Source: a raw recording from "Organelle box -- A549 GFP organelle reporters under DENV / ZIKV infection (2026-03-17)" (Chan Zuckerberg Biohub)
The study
Live A549 human lung adenocarcinoma cells, each well carrying one GFP-tagged organelle marker (NPM1, H2BC21, ACTB, SLC3A2 or G3BP1), are imaged in 3D every 6 h on a spinning-disk confocal, with Dengue virus, with Zika virus or uninfected.

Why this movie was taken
It is one field of many in an organelle-by-infection time course, not chosen for what it shows; it may be uneventful. It comes from Zika well D2 (9 fields filmed; they may overlap and are not independent replicates). Left: GFP-H2BC21, a chromatin marker, as a maximum projection that may not span the cells' whole depth; gamma 0.7, fixed contrast, brightest parts can saturate. Right: label-free phase reconstructed from brightfield, one plane. There are only 5 frames, at 0, 6, 12, 18 and 24 h after the first; filming began a few hours after virus was added, dose not given. Scale 0.353 µm per pixel. No channel reports which cells are infected. Cells can move, divide or detach unseen between frames. Bleaching, drift and focus are uncorrected.

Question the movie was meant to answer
Over 24 h in a Zika-exposed well, do the number, shape, brightness or chromatin texture of nuclei, or the cells' appearance in phase, change, and if so when?

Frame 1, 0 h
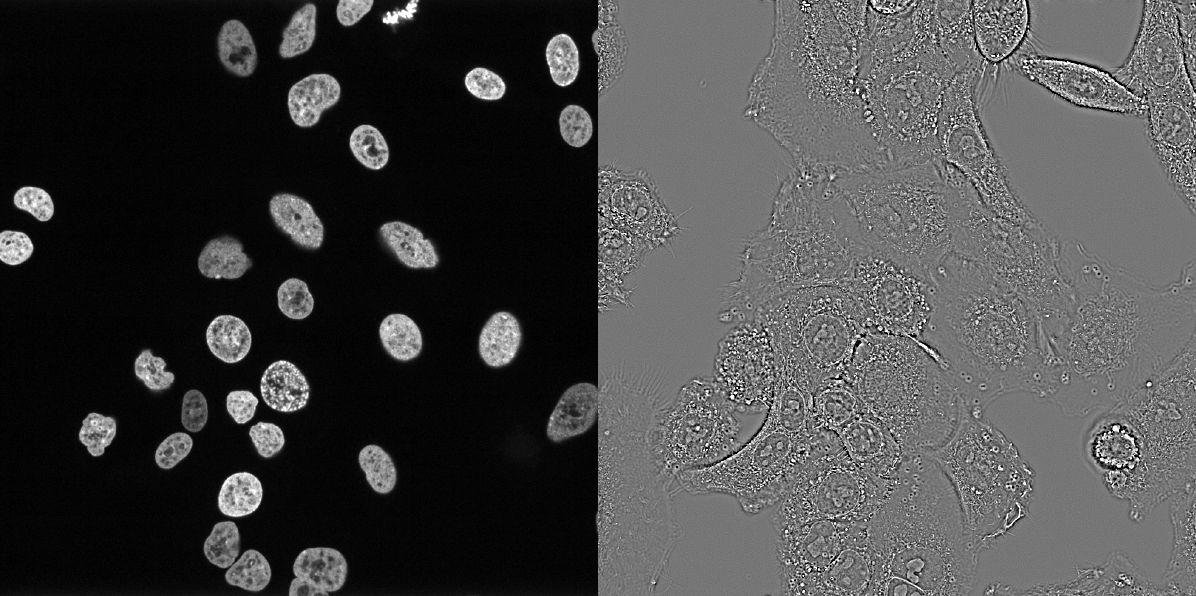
These A549 cells are an epithelial line derived from human lung adenocarcinoma. They carry GFP-H2BC21, a core histone H2B built into nucleosomes, so its signal maps DNA packing: dense heterochromatin is bright, and nucleoli, poor in chromatin, appear as dark holes. Zika is an RNA virus that replicates on remodelled ER membranes in the cytoplasm, so any nuclear change would probably be indirect, through stress, cell-cycle disturbance or death. In other work, infected cells can develop cytoplasmic vacuoles and later die, which phase might reveal. Nothing here identifies infected cells.

At this first time point the population looks mostly healthy and is cycling. About thirty nuclei are in view, mostly smooth ovals with fine chromatin and clear nucleoli. A dense, jagged chromatin bar at the upper edge, within a rounded-up cell in phase, is probably a metaphase plate seen side-on. One nucleus in the central cluster has coarse bright granules throughout, probably early prophase condensation, though stress-related compaction is possible. Several nuclei are lobed or notched, which is common in cancer lines and not evidence of infection.

Most cells are flat and spread, with granular cytoplasm around their nuclei and open substrate between groups. One compact, granular round body lies over almost no histone signal, so it is probably a dead cell or its remnant.

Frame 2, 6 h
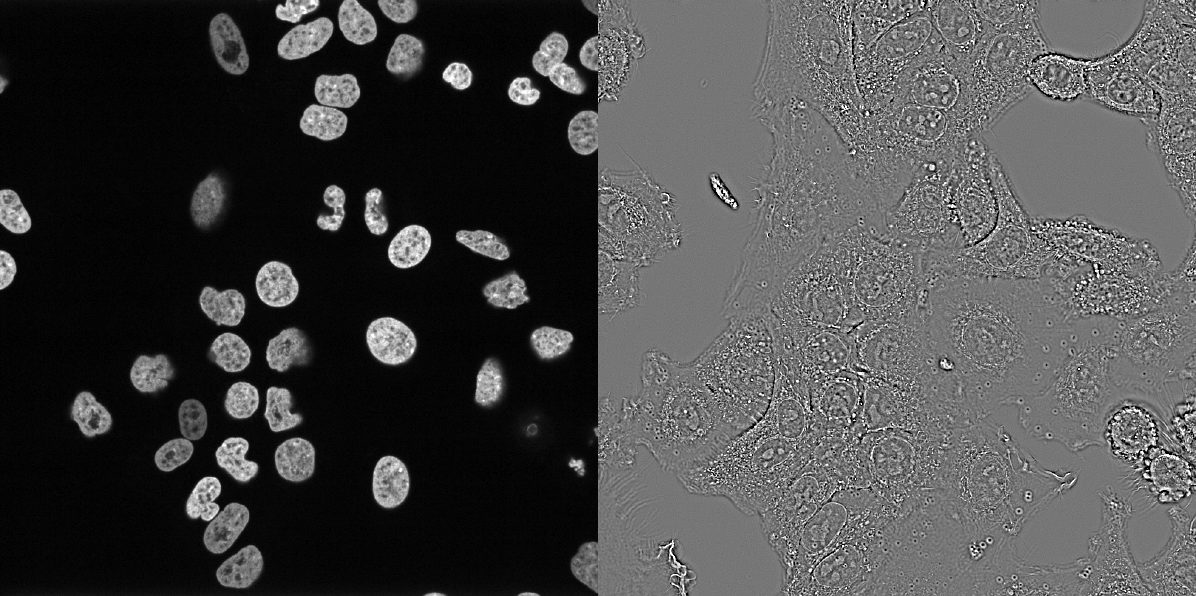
The population is growing: roughly 45 nuclei are now in view, up from just over 30. That is too steep for division alone in a line with a roughly one-day cycle. Cells also arrive at the margins, since nuclei cut by the field edge about double, while those wholly inside rise from about 27 to 34. Divisions have completed. Two small bright nuclei near the upper right lie in small, joined cells, a close pair of small lobed nuclei sits in the centre, and an abutting pair near the top lies where one large nucleus was; all look like sisters. The metaphase plate and the coarsely granular nucleus are gone. In the granular one's place lie two irregular nuclei, each with about half its histone signal, probably its daughters.

More nuclei in the central cluster are now deeply indented or kidney-shaped, including those two. Recent mitosis, with envelopes still unrounded, fits them best. Crowding could also contribute. In other work Zika's replication compartments converge beside the nucleus (PMC10754076), and such a mass might press on it, but nothing here reports one. Chromatin remains finely textured.

Death is local: at the right, rounded, granular bodies have increased from one to three, one cut by the field edge. One overlies a small, jagged histone fragment, probably an apoptotic remnant. Most neighbours stay spread, without obvious widespread vacuolation.

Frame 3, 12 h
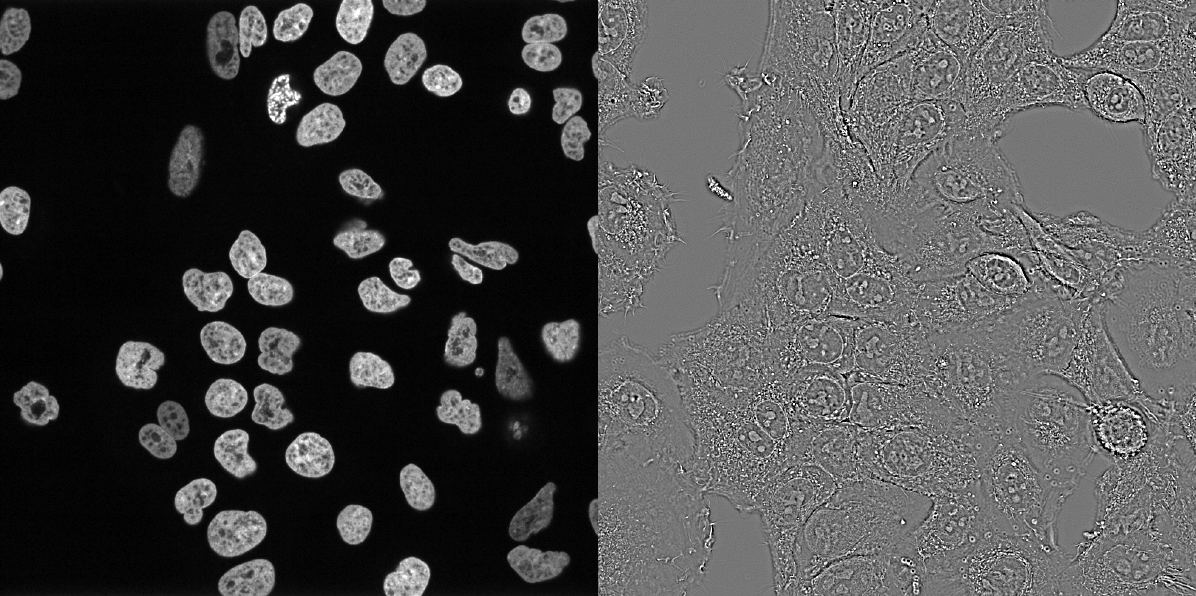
The population is still expanding, with a little over fifty nuclei now in view against about 45, and open substrate has fallen from about a fifth of the field to an eighth. Division contributes: a large round nucleus high in the central cluster has been replaced by two touching nuclei, and phase shows no clear cell border between them, so cytokinesis may have failed or be unfinished. No metaphase or anaphase is caught. One nucleus near the top has very bright, coarse chromatin and a jagged outline. It could be entering mitosis or compacting under stress, and its cell is not distinctly rounded in phase.

At least four indented nuclei in and beside the central cluster keep their indentations from 6 h, among them the two probable daughters of the nucleus that was condensing at 0 h. A shape that lasts this long is not just a brief stage of envelope reassembly, although it may have begun at mitosis. More deeply lobed nuclei have appeared nearby, and one small, separate chromatin body may be a micronucleus. Pressure from a perinuclear compartment, infection-related or not, remains possible, as does ordinary cancer-cell irregularity. Chromatin is mostly still finely textured. At the cluster's left edge, a kidney-shaped nucleus carries nearly twice its 6 h histone signal, consistent with DNA replication despite its shape.

Death stays sparse: one granular round body remains prominent on the right, over faint histone fragments, while the others have left view or detached. Widespread vacuolation is not evident.

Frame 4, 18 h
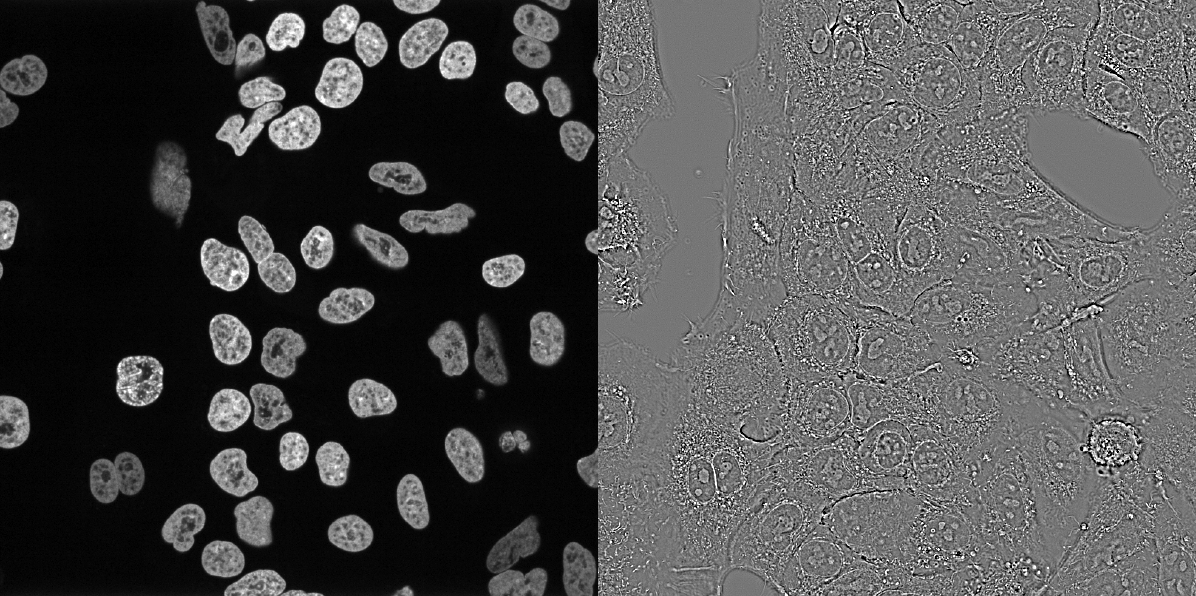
Growth continues and the layer is closing: about 55 to 60 nuclei are in view against a little over fifty, and cells have covered most of the lower gaps and narrowed the upper-right one. Division probably contributes: two smaller nuclei in adjoining cells now occupy the place of a large round nucleus low in the central cluster, most likely its daughters.

The jagged, condensed nucleus near the top is gone. Folded nuclei with ordinary fine chromatin lie nearby, so mitosis or reversible compaction fits better than death, though identity is uncertain. At the cluster's left edge, a nucleus where a kidney-shaped one lay at 12 h now has coarse bright granules, suggesting prophase. If it is the same nucleus, indentation has not stopped its cell cycling.

Two other central nuclei keep their indentations, consistent with lasting pressure or intrinsic irregularity. The dying cell on the right remains round over compact chromatin globules, probably apoptotic. Neither widespread death nor vacuolation is evident, which does not rule out infection.

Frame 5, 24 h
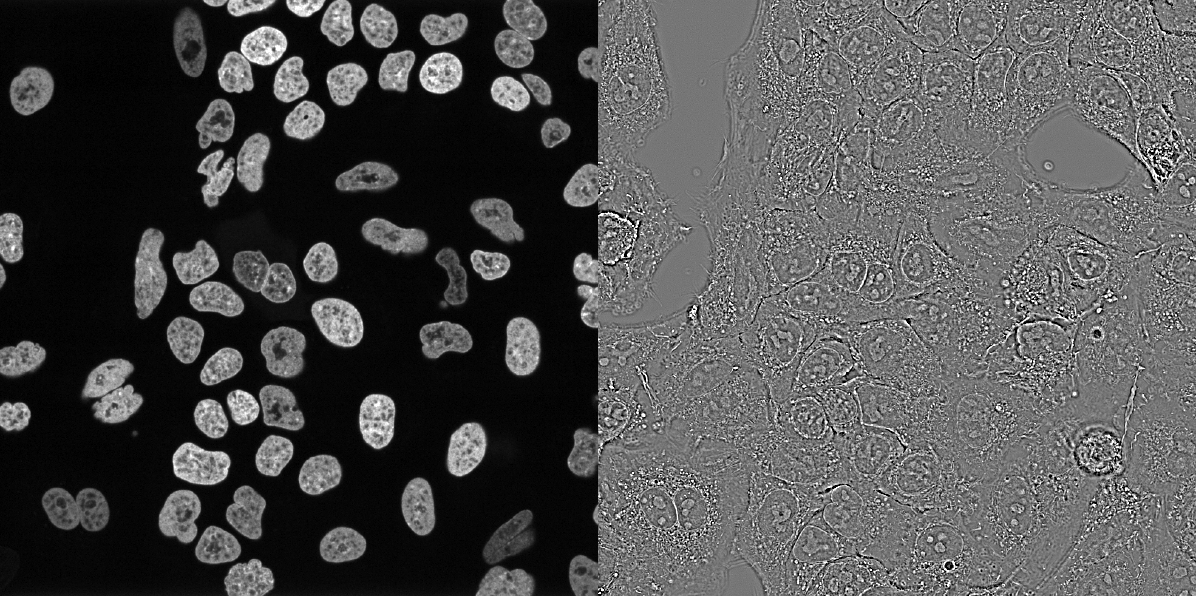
The population keeps dividing, with nuclei rising from about 60 to nearly 70, so any infection has not halted growth across the field. The coarse-chromatin nucleus at the cluster's left edge has been replaced by two adjacent, lobed nuclei carrying about two thirds of its histone signal each, which supports prophase at 18 h. In the central cluster, three other large nuclei are each replaced by two smaller ones, probably three more divisions. Cells have also narrowed the upper-right gap further.

One cell high in the central cluster behaves differently. Its two touching nuclei have lost about 40% of their histone signal since 18 h, while the neighbours have not, and a faint histone signal now fills the flat cytoplasm around both. One shared cytoplasm fits a binucleate cell. The signal may have escaped through a failing nuclear envelope or been freed by histone breakdown, an early injury or a stress whose cause is not shown. In phase the cell is still attached, with intact-looking nuclear outlines.

Nuclear irregularity remains patchy. Two indented nuclei in the central cluster keep their notches with little gain in histone, and a folded nucleus toward the top of the sheet appears more deeply lobed, with small buds, but without the dense globules typical of apoptosis. On the right, one cell with coarse, droplet-filled cytoplasm holds a dim, dumbbell-shaped nucleus and may be stressed.

The dead or dying cell on the right stays round and granular over only a faint histone blur, perhaps because its remnants are out of focus or degraded. Across 24 h the clearest change is roughly doubled nuclear number, without a field-wide shift in chromatin texture, widespread death or vacuolation. Without an infection marker, neither the nuclear shapes nor the leaking cell can be attributed to Zika.

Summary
A549 cells grow as a spreading epithelial sheet, and GFP-H2BC21 shows their DNA packing through interphase, mitosis and death. At 0 h about 30 nuclei were in view, with a probable metaphase plate and a probable prophase nucleus. By 6 h about 45 were present, including likely new sisters, then a little over 50 at 12 h, 55 to 60 at 18 h and nearly 70 at 24 h. The rough doubling over a day fits division, but the first step is too steep for division alone and includes cells arriving at the margins. Halved histone signals at several sites support divisions, most clearly four between 18 and 24 h, one of them from the nucleus that looked like prophase at 18 h.

Open substrate fell from about 27% to 5% of the field. Some central nuclei stayed notched or lobed for 18 h. Death stayed sparse: a round granular body on the right persisted throughout, with chromatin fragments in focus only at some times. At 24 h one cell with two nuclei had lost part of its nuclear histone signal and showed a faint signal through its cytoplasm.

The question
The movie answers this partly. Nuclear number rises in every frame, about twofold overall; two uninfected fields of this experiment also rose about 2.1 to 2.3-fold. Clearly indented nuclei rise from one in 27 at 0 h to roughly a quarter or more from 12 h. That start is unusually low: two other fields of this well began at about 20 to 40%, and uninfected fields had about 18 to 30% throughout, with lobed nuclei too. The change therefore cannot be assigned to infection, although the three Zika fields at 24 h (30 to 47%) lie above the two uninfected ones (18 and 25%), with one well each. Nuclear area hardly changes, median brightness falls by about a tenth, with bleaching uncorrected, and texture shifts little. Coarse chromatin affects single nuclei (0, 12 and 18 h), and most fit mitosis. In phase, the sheet becomes denser, with one droplet-filled cell at 24 h but no widespread vacuolation or death. In other work, A549 cells given a high Zika dose begin to round at about 24 h after infection and have detached by about 60 h (PMC9431523), while at low dose confluency was unaffected for six days (PMC7349056). Quiet fields here are therefore compatible with infection or with its absence.

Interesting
1. Two dim nuclei low on the cluster's left side stay together throughout, with no clear cell border between them in phase, touching from 12 h and sharing one granular cytoplasm by 18 to 24 h. At 0 h one was nearly twice as bright as the other; by 18 h they were about equal, while their summed signal fell only slightly. Equalisation is what shared histone in one cytoplasm would produce, and the initial difference favours fusion of two cells over failed cytokinesis, though focus could contribute. Confidence is high that it is one pair, low on fusion. SLC3A2 imaging with photoconverted histone in one nucleus would test it.

2. Two neighbouring nuclei indented from 6 to 24 h probably descend from the 0 h prophase nucleus. Their histone signal barely rises, while a rounder neighbour's rises by more than half and then splits between two nuclei. They may be held in G1 with defective envelopes. Yet a notched nucleus at the cluster's left edge nearly doubled its histone, entered prophase and left two lobed daughters, so indentation alone does not stop the cycle. Confidence is moderate. Lineage tracking with lamin, p21 and viral-antigen staining beside uninfected wells would separate these.

3. The cell with cytoplasmic histone at 24 h holds two nuclei that appeared at 12 h in place of one, with no clear border between them. Failed cytokinesis followed by envelope leakage is a guess; histone degradation or early death is another. No comparably large signal of this kind was found in the focused uninfected frames examined. A nuclear-import reporter with viral-antigen staining would show whether the envelope had opened and whether the cell was infected.

